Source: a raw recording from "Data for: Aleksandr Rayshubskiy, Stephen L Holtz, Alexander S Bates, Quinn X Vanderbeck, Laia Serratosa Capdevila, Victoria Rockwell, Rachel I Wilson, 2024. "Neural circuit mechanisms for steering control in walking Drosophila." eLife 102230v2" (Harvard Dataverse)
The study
The authors examine neural circuits that control steering in walking Drosophila. This part of the deposit holds 177 two-photon trials of the central complex, from four experimental and four control flies. Judging by file names, it was collected to test how puffs meant to activate P-EN1 neurons affect E-PG compass neurons; controls apparently lack the P-EN1 driver.

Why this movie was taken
It is one experimental trial among many, not chosen for what it shows. Inferred genotype: GCaMP6f (brighter when calcium rises) in E-PG neurons and the ATP-gated channel P2X2 in P-EN1 neurons. Top: green, inferred GCaMP6f; magenta, red detector of unknown source. Bottom: green dF/F of the same field, black-red-yellow-white for 0 to 2.8, relative to each pixel's 20th percentile. There are 250 frames, 0.2421 s each, covering 0 to 60.5 s. Inferred puffs: 1.8, 7.1, 19.5, 40.9 and 58.2 s; substance (presumably ATP), dose and site are not recorded. Each frame averages 3 volumes of 16 planes, so depths overlap. Smoothed, with no motion correction: brain movement can alter dF/F. The neuropil is unnamed and may leave the field; scale and orientation are unknown. Walking is not shown.

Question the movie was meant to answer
Does the green signal change in level or position over the trial, and is any change related in time to the puffs?

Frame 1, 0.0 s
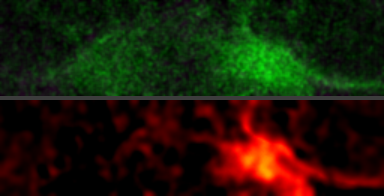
E-PG neurons are the fly's compass cells. In other work, each one has dendrites in a wedge of the ellipsoid body and sends axons to the protocerebral bridge and gall. Recurrent excitation and broad inhibition let one group of wedges win, forming a "bump" of activity that tracks heading. P-EN1 neurons, which are driven by turning, receive E-PG input in the bridge and project back to the ellipsoid body offset by about one wedge, which pushes the bump around. Here P-EN1 cells presumably carry P2X2, a cation channel that flies do not normally have, so a puff of ATP should depolarize them and could drag the E-PG bump with them, with no turn needed.

Before the first inferred puff at 1.8 s, the E-PG population is already active on one side: calcium is well above each pixel's quiet level in one patch of neuropil, while the opposite side, faintly outlined by resting GCaMP6f, stays near baseline. Two thin processes leaving the active patch are also raised, so calcium is probably elevated in the neurites of the same active cells. This fits a spontaneous bump, although the neuropil is unnamed and may be cropped, so I cannot assign a heading or rule out a second active site.

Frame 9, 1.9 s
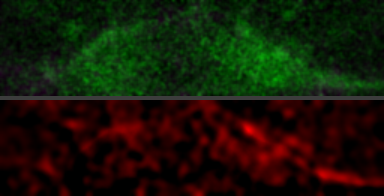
The E-PG bump is already failing before the puff, then is lost quickly around it. Calcium in the active patch rises slightly to 0.2 s, eases from about 0.7 s and levels off near 45% of its peak by 1.5–1.7 s. GCaMP6f usually decays within several hundred milliseconds, so this slower decline probably reflects firing that tapers off rather than stopping. The inferred puff at 1.8 s therefore meets a weakened bump, not a silent compass. By 1.9 s calcium has halved again within a single frame, so some further loss of drive coincides with the puff.

No equally strong patch has replaced it: the opposite side gains only faint, scattered signal. Before the puff, the bump may have been moving to wedges outside the field as the fly turned, or E-PG drive may have weakened; in other work bump amplitude grew when flies became more active [PMC5440168]. Walking is not shown, so I cannot choose between these. Resting GCaMP6f still outlines both sides, which argues against a gross loss of focus. The process leaving the active side remains modestly raised.

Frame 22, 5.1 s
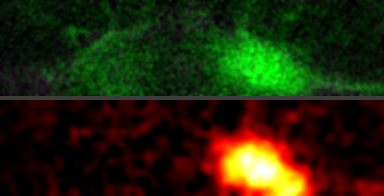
The middle E-PG cells activate after the first inferred puff, then the compass becomes active again on the side that held the first bump. From 2.2 s, about 0.4 s after the puff, calcium rises between the two sides, at the cropped edge of the field, and peaks at 2.4–2.7 s while the old bump disappears completely. A curved strand along the old side's outer margin brightens in the same frames, probably neurites of the newly active cells. The brain hardly moves as this begins, so movement does not explain it. This timing suits P-EN1 drive shifting the bump, although a turn could do the same. At about 3.2–3.4 s the brain drops toward the cropped edge and hides the patch, which reappears weakly at 3.6–4.1 s and is nearly gone by 4.6 s.

The formerly active side rises only faintly by 4.6 s, then strongly by 4.9–5.1 s, while the opposite side stays low. Such compact, one-sided recruitment fits recurrent excitation with broad inhibition. Coming about 3 s after the puff, it is probably not a direct P2X2 effect.

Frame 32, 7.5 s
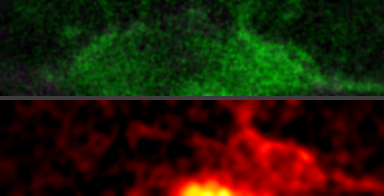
The E-PG compass holds its bump on one side for about two seconds, then abruptly loses it around the second inferred puff, while E-PG cells in the middle become active. From 5.1 to 7.0 s the patch stays in place and strengthens overall, and calcium in its two processes also rises. Such persistence fits recurrent excitation sustaining the bump.

By 7.5 s, about 0.4 s after the puff, calcium there has fallen to under a quarter of its peak and a strong patch sits between the two sides, at the cropped edge. The drop is far steeper than the slow decline before the first puff, so firing probably stopped almost at once, as expected if new wedges recruit inhibition that silences the old ones. A similar site lit up after the first puff, which strengthens the case for P-EN1 drive. A coincidental turn remains possible, but the tissue barely moves between 7.0 and 7.5 s. The raised outer margin of the old side is therefore probably a strand of active neurites, as after the first puff.

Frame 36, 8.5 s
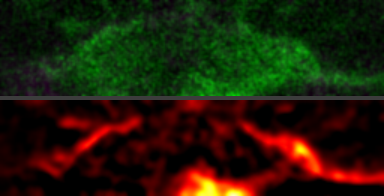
The E-PG bump now sits in the middle group of cells, while the last calcium inside the formerly active side clears by about 8.0 s. The middle patch peaks at 7.7 s and is still at about 70% of that at 8.5 s, 1.4 s after the inferred puff, spreading slightly toward the old side. GCaMP6f decay alone would have dimmed it more, so these cells are probably still firing, held by recurrent excitation, continuing P-EN1 drive or both. Brain movement hid part of the first response, so I cannot say whether the two differed in duration.

The old side keeps a narrow bright margin, strongest at 8.0 s, when the tissue is almost in its resting position. It rises and begins to fade with the middle patch, so it is probably a strand of neurites belonging to those E-PG cells, running along the neuropil's outer edge. The strip that outlines the opposite side by 8.5 s is different: it appears as the brain shifts away from the cropped edge, without activity inside it, and is probably movement. That shift may also expose more of the middle patch, but does not explain the silence of the old patch's interior.

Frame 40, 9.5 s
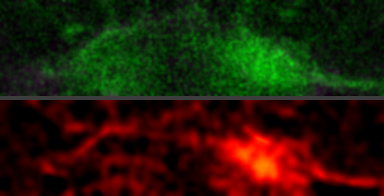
The E-PG bump leaves the middle group and returns to the side it occupied before the second puff. Calcium in the middle patch falls steadily from 8.5 s to about 30% of its peak by 9.2 s and under 20% by 9.5 s, so firing there was probably ebbing or had stopped. The old side's interior starts to rise as the middle fades, modestly at 9.2 s and strongly by 9.5 s. With no clear patch sweeping between them, activity probably handed over from one group to the other, although a fast sweep could be blurred.

The first puff was also followed by middle activity, then a return to this side. The compass may have been displaced by P-EN1 drive and then pulled back by visual input or a corrective turn, as reported in other work, but walking is not shown. The old side's outer strand fades with the middle patch, while the opposite rim weakens as the brain settles back toward the cropped edge. That could hide some of the middle patch, but would hardly fill the old side's interior.

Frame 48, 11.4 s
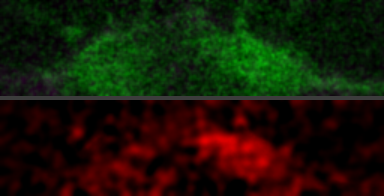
The E-PG bump peaks on the side it had just regained, then fades in place with no puff nearby. Calcium there climbs from 9.5 s to a maximum around 9.7–10.2 s, and the process leaving that side rises with it. The patch covers almost the same territory throughout, so recurrent excitation is probably strengthening the same group of cells. Signal then falls from 10.4 s to about 30% of its peak by 11.4 s, along with the process. This gradual loss resembles the slow decline before the first puff, not the abrupt loss at 7.5 s, so E-PG firing probably tapers off.

The last inferred puff was over four seconds earlier, so bump loss alone is not a sign of P-EN1 drive. No strong middle patch appears this time; the opposite side is only faintly, diffusely raised at 11.4 s, too little to call a new bump. Reduced drive or a shift to wedges outside the field could both explain this. The opposite rim vanishes and returns at 10.4–10.7 s, so small brain movements continue.

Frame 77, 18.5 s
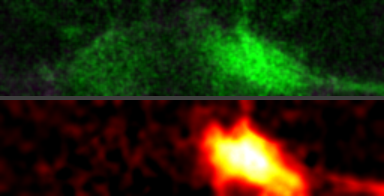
The E-PG compass goes quiet for several seconds, flickers on the side where the bump had faded, then ignites there, with no inferred puff since 7.1 s. Calcium falls almost to background by 13.8 s, and no strong patch appears elsewhere. A faint excess at 15.1–16.0 s grows to nearly half of the coming peak by 16.5–17.5 s, wavers, and sinks again by 18.0 s. It then multiplies more than fourfold within about half a second to become intense at 18.5 s, along with both processes. Weak drive therefore sustained partial activity for two seconds without tipping the network, and recurrent excitation probably took over only after a further push, perhaps as the fly became more active, although a bump outside the field could have returned. The opposite side is slightly dimmer from 16.3 s onward but does not dim further at ignition, so it is weak evidence for inhibition.

Because the bump rebuilds here without a recent puff, the earlier returns to this side need not have been corrections after P-EN1 displacement, as I suggested. The puff at 19.5 s should now meet a strong, visible bump, a clearer test than the first.

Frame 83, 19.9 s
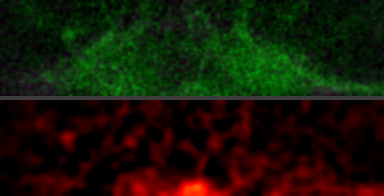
The E-PG bump holds its place until the third inferred puff at 19.5 s, then collapses within about half a second as E-PG cells in the middle begin to activate. Calcium in the active side eases from its 18.5 s peak but stays high through 19.4 s, falls sharply at 19.7 s and is almost at background by 19.9 s. So fast and complete a loss suggests that firing stopped near the puff, probably because P-EN1 drive recruited other E-PG cells and, through them, inhibition.

The middle site begins to rise at 19.7 s and is clearly active by 19.9 s at the cropped edge, with weaker signal extending toward the opposite side. All three puffs have now been followed by activity there within about 0.6 s, each time as the bump on the usual side vanished, although the first had already weakened. This makes coincidental turning less likely. Brain movement is a weak explanation: the tissue shifts very little, and resting GCaMP6f still outlines both sides. A puff-evoked turn or startle remains possible without P-EN1 activation.

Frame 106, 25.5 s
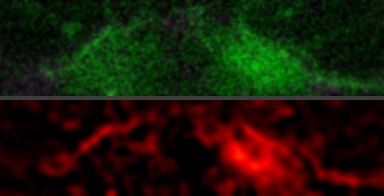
The E-PG bump carries on past the middle and, for the first time here, settles on the opposite side before activity returns to its usual side. Calcium in the middle group peaks at 20.2 s, declines through 21.1 s, then gives way by 21.6–21.9 s to a broad patch filling the opposite side's interior, strongest at 22.1–22.4 s, almost 3 s after the puff. This order, old side to middle to opposite side, fits P-EN1 drive pushing activity through successive wedges, with inhibition silencing those left behind. A sustained turn could do the same, and the middle bumps after earlier puffs did not visibly travel on to this side. The usual side's outer strand lights and fades with the middle group, again without much brain movement, so it probably belongs to those cells.

The opposite-side patch is still there at 22.8 s, mostly faded by 23.6 s and nearly gone by 24.5 s, so the bump weakened or left the field. The usual side flickers briefly at 23.8 s, and by 25.5 s its interior and lateral process are raised, probably as recurrent excitation rebuilds a bump there. A rim along the opposite side shows a small brain shift, which would not readily fill that interior. Six seconds after the puff, this return need not be a response to it.

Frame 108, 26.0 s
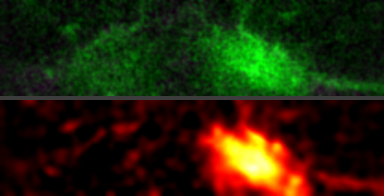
The E-PG cells on the usual side ignite into a full bump within half a second. Calcium in this patch is modest at 25.5 s, clearly higher through its interior by 25.8 s and nearly three times its 25.5 s level by 26.0 s, while the active territory widens slightly toward the middle. The ignition at 18.2–18.5 s was at least as steep, but came after two seconds of wavering partial activity; here the climb starts from baseline at about 25.0 s. Both look like recurrent excitation outrunning inhibition. An added push, such as self-generated turning or visual input, is possible. The last inferred puff was 6.5 s earlier, so direct P-EN1 drive is unlikely.

The opposite side's GCaMP6f signal dims slightly as this side rises, which fits broad inhibition, but a small brain shift in the same frames could contribute. It could hardly produce so large a gain across the active interior. Once that shift is allowed for, calcium in both the upper and the lateral process climbs with the bump, so it probably spreads through the neurites of the active cells.

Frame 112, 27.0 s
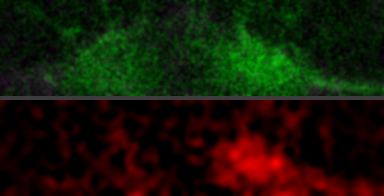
The E-PG bump peaks at 26.2 s, then gives way almost as abruptly as it ignited, with no inferred puff since 19.5 s. Calcium is already lower by 26.5 s and halves by 26.7 s across the whole patch, at about the pace of GCaMP6f decay, so most of the firing probably stopped or fell sharply near the peak. The patch then dims only slowly to 27.0 s, keeping about 30% of its peak, which suggests the same cells keep some weak drive rather than going silent.

No strong patch appears in the middle or on the opposite side. A shift to wedges outside the field or a brief loss of drive could both explain this; focus loss is less likely, since both sides stay outlined. Rapid loss can therefore happen without a puff, but this one is incomplete. After the three puffs so far, the bump fell close to baseline within about a second and middle cells took over, as expected if competing wedges actively silenced it. The puff-timed middle activity remains the better evidence for P-EN1 drive.

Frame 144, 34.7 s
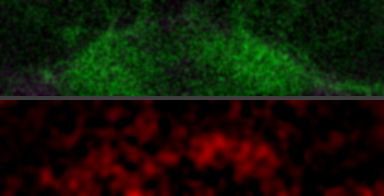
The E-PG cells on the usual side lose their remaining drive and stay quiet for about five seconds, while the opposite side briefly becomes weakly active, with no inferred puff nearby. Calcium on the usual side is still modestly raised at 28.2 s. That is too long after the 26.2 s peak for GCaMP6f decay alone, so some weak firing probably did persist. By 29.6 s the interior is near baseline, and it stays there through 33.5 s.

At 30.1–30.6 s a compact weak patch fills the inner, cropped part of the opposite side, at nearly half the strength reached there after the third puff, and it flickers again at about 31.5–32.0 s. The usual side is at its darkest then. This looks like a faint bump, or the visible edge of one lying beyond the field, rather than a silent compass. It also shows that the opposite side can become active without a puff, and without a middle patch beforehand. Low E-PG drive in a quiet fly could explain the weakness; resting GCaMP6f outlines both sides, so gross focus loss would not.

At 34.7 s a weak patch reappears on the usual side, mainly its inner part toward the middle, without matching lateral-process signal. The opposite side does not dim, so any new bump is probably too weak to recruit much inhibition.

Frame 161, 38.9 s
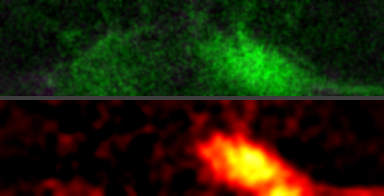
The E-PG compass stays quiet for about three more seconds, then the cells on the usual side ignite into a full bump. The weak patch seen at 34.7 s breaks up by 35.5 s, so it was a brief fluctuation rather than the start of a rebuild. Both sides are near baseline at 37.4–38.1 s. Calcium on the usual side then roughly doubles with each frame from 38.4 s, and by 38.9 s it is high across that side and raised along both its lateral and upper processes.

A climb from baseline within about 0.8 s suggests that recurrent excitation amplified a sudden input, perhaps movement onset, or that a bump entered from wedges outside the field. The brain shifts toward the cropped edge as the bump ignites, which fits a fly beginning to move, but walking is not shown. The last inferred puff was over 19 s earlier, so P2X2 drive is very unlikely. The opposite side is dimmer than at 34.7 s but was already low before ignition, so it is weak evidence for inhibition here. If this bump lasts, the 40.9 s puff will meet an active compass again.

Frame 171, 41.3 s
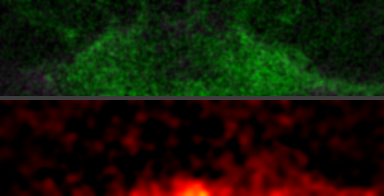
The E-PG bump holds its place, weakens before the fourth inferred puff, then is lost as the middle group becomes active. Calcium on the usual side stays near its peak to 39.6 s, then eases to roughly half by 40.8 s without moving much, so drive to these cells was already falling before the 40.9 s puff. By 41.3 s, about 0.4 s after it, only a faint residue remains, a steeper drop that fits firing cut off by inhibition.

Over the same half-second, the middle cells go from near baseline to a clear patch at the cropped edge. All four puffs so far have been followed by activity there within about 0.6 s, which strengthens the case for P-EN1 drive; the bump loss is weaker evidence, since the decline began first. Both sides stay outlined without strong rims, so brain movement explains this poorly, but a puff-evoked turn remains possible.

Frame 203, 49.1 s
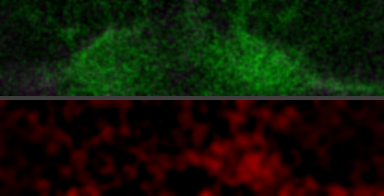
The E-PG bump stays with the middle group for over a second after the fourth puff, moves onto the opposite side, then fades. At 42.5 s, 1.6 s after the puff, calcium in the middle is still about 60% of its peak, too late for GCaMP6f decay alone, so those cells are probably still firing. By 43.5 s a broad patch fills the inner part of the opposite side and much of its interior, while the usual side is dark inside; by 44.0 s it has already weakened. This repeats the order and delay seen after the third puff, at roughly two-thirds of the strength, which supports P-EN1 drive pushing activity one way around the compass, although a puff-evoked turn would look the same. The usual side's bright outer strand at 42.5 s again accompanies the middle patch, without brain movement. The brain then drops sharply toward the cropped edge near 43.0 s and swings back past its resting position, hiding part of the path between the two sites; the rims on both sides at 44.0 s are movement.

Both sides are near baseline by 45.2 s, and the opposite side shows only faint signal through 47.9 s. At 49.1 s, the usual side's interior rises modestly, without a clear lateral-process signal. It could be an early rebuild or a fluctuation like that at 34.7 s; returns come at very different delays after the puffs, so they are probably not timed by them.

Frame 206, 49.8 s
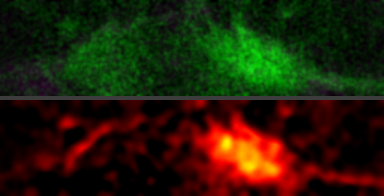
The E-PG cells on the usual side ignite into a full bump within about a quarter of a second, after idling at a weak level. Calcium there stays modest and roughly level from 49.1 to 49.6 s, then jumps across the whole interior by 49.8 s, with the lateral process rising in the same frame. The modest signal at 49.1 s therefore looks like low-level activity before ignition, unlike the fluctuation at 34.7 s. A plateau followed by a jump suggests a sudden added input, amplified by recurrent excitation, rather than slow growth of the weak activity. The last inferred puff was almost 9 s earlier, so P2X2 drive is very unlikely.

The opposite side stays dark inside, as broad inhibition would predict. Its outer rim appears at 49.6 s, just before ignition, and strengthens by 49.8 s, so the brain probably shifted. Perhaps the fly began to move, which could also have supplied the input, but walking is not shown. Movement alone would hardly fill the interior so strongly.

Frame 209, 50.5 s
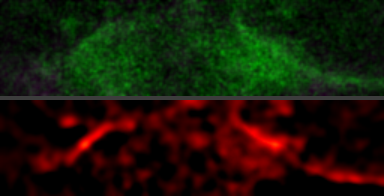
The E-PG bump on the usual side lasts only about half a second at full strength, then collapses with no inferred puff since 40.9 s. Calcium stays high through the interior at 50.1 s, eases by 50.3 s, first in the part nearest the middle, and falls to a weak residue by 50.5 s, a little under 30% of its peak. Firing probably stopped or fell sharply around 50.1–50.3 s. Like the 26.2 s bump, this one ignites and fails quickly but leaves a residue, so abrupt loss again needs no P-EN1 drive, whereas the losses after puffs were more complete.

No middle patch follows, unlike after the puffs, and the opposite side gains only faint, scattered signal. Drive may have been withdrawn, or the bump may have moved into wedges outside the field. Strong rims on both sides show that the brain is displaced away from the cropped edge by about as much as anywhere in the trial; the drop across the interior remains once this is allowed for. The lateral process looks bright after the bump fades, but most of that is the same displacement: followed with the tissue, its calcium falls together with the bump.

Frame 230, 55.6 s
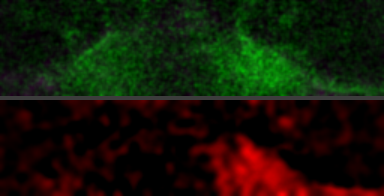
The E-PG cells on the usual side make two weak, failed attempts to restart, then become moderately active again, with no inferred puff since 40.9 s. The residue of the last bump is nearly gone by 51.5 s. At 52.2 s calcium rises modestly in the interior without a clear lateral-process signal, but it is lost by 53.0 s, like the fluctuation at 34.7 s. A second, similarly weak rise comes at 54.2–54.4 s and is gone by 54.7 s. Drive was probably too weak or brief each time for recurrent excitation to take over.

The field is near baseline at 54.9–55.4 s. By 55.6 s calcium is raised across the whole usual side, though well below earlier peaks, while the opposite side stays low. This could be a bump igniting or one held at moderate strength. The lateral process and the side's outer margin have moved toward the cropped edge, so the brain shifted, which makes the process's dF/F unreliable; a shift alone would hardly fill one interior and spare the other. If this activity lasts, the 58.2 s puff will test it.

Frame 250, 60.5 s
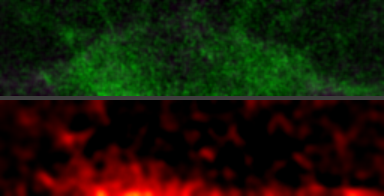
The E-PG compass responds to the fifth inferred puff with middle activity that again shifts toward the opposite side. The usual side's moderate activity did not last: calcium falls by 56.4 s, revives briefly at 56.9 s, then stays weak to 58.1 s, so the 58.2 s puff meets only a faint bump. By 58.8 s the middle cells are strongly active at the cropped edge, with signal already spreading toward the opposite side, and the usual side's interior is near baseline. This middle response is as large as any in the trial although so little visible activity preceded it. P-EN1 drive therefore probably adds excitation as well as moving a bump, unless one lay out of view; in other work, activating P-EN neurons raised E-PG calcium directly [PMC5440168].

The middle patch persists at 59.8 s, then by 60.5 s activity lies along the opposite side's cropped edge and partly fills its interior, as after the third and fourth puffs. The usual side's outer strand is bright at 59.3–59.8 s with almost no brain movement, so it probably belongs to the middle cells, as before. All five puffs precede middle activity within about 0.6 s, and no puff-free period shows a comparable patch: the largest spontaneous rise there is less than half of the weakest response. The response is therefore almost certainly puff-linked, but this trial alone cannot separate P-EN1 activation from a puff-evoked turn.

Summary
E-PG cells hold heading as a bump of activity, probably kept local by recurrent excitation and broad inhibition. P-EN1 input can shift it. Here one side is the usual site: calcium is high there at 0.0, 4.9–7.0, 9.5–10.2, 18.5–19.4, 26.0, 38.9–39.6 and 49.8–50.1 s. Most of these bumps ignite within a second, sometimes after seconds of weak, wavering activity, and several collapse without a nearby puff. In quieter periods a faint patch can appear on the opposite side instead (30.1–30.6 s), so low drive and a bump beyond the cropped field are both possible.

After each inferred puff, a middle group becomes active (2.4, 7.5, 19.9, 41.3 and 58.8 s) and any bump on the usual side vanishes. After the first two, activity later returns to the usual side. After the last three, it shifts to the opposite side (21.9, 43.5 and 60.5 s), 2–3 s after the puff, as expected if drive passes through successive wedges. Brain movement hides parts of some paths, but the middle and opposite patches remain when the frames are aligned. The movie ends with activity still on the opposite side's cropped edge.

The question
Largely answered for this trial: the green signal changes in both level and position, and one change is timed by the puffs. Middle activity follows all five within about 0.6 s, at 1.7–2.5 dF/F; the largest rise there away from puffs is 0.65. No set of random times reproduced so consistent a response. Loss of the usual-side bump is weaker evidence: it was under way before the 1.8 and 40.9 s puffs and occurs without one at 26.7 and 50.5 s, although puff-timed losses are more complete. Returns to the usual side have no consistent delay.

Other trials point to P-EN1. A single puff in another trial of this fly evoked the same middle patch from near-silence, and a trial without puffs showed none. A second experimental fly, whose field shows a ring-shaped neuropil, responded at one fixed place to all five puffs. In two trials of a control fly without the driver, 13 puffs gave no consistent response although bumps came and went. This makes startle or pressure alone unlikely, but it is only one control fly, seen from a different view. Walking data are needed to rule out a contribution from turning.

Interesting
1. The puff may call up a fixed site rather than shift the bump by a fixed step. The middle group activates even when little visible activity precedes it (58.2 s here, and the single-puff trial), perhaps because ATP reaches some P-EN1 cells more than others. Moderate confidence, since a bump could lie out of view. Test: image the whole ring and puff at many starting bump positions and pipette positions.

2. E-PG bumps repeatedly ignite and fail at one site without puffs (26.0–26.7 and 49.8–50.5 s). These spontaneous losses leave a residue of 20–30%, whereas those around puffs go close to baseline. Withdrawn drive and active inhibition by competing wedges might explain the difference. The recurrence is clear; the cause is not. Test: align whole-ring activity to walking and visual cues.

3. A curved strand along the usual side's outer margin lights with the middle group after every puff, unrelated to brain displacement. It is probably a neurite bundle of those E-PG cells and could identify them even though their wedge is cropped. The lateral and upper processes instead follow the usual-side bump. Moderate confidence. Test: trace single E-PG cells in the same view.

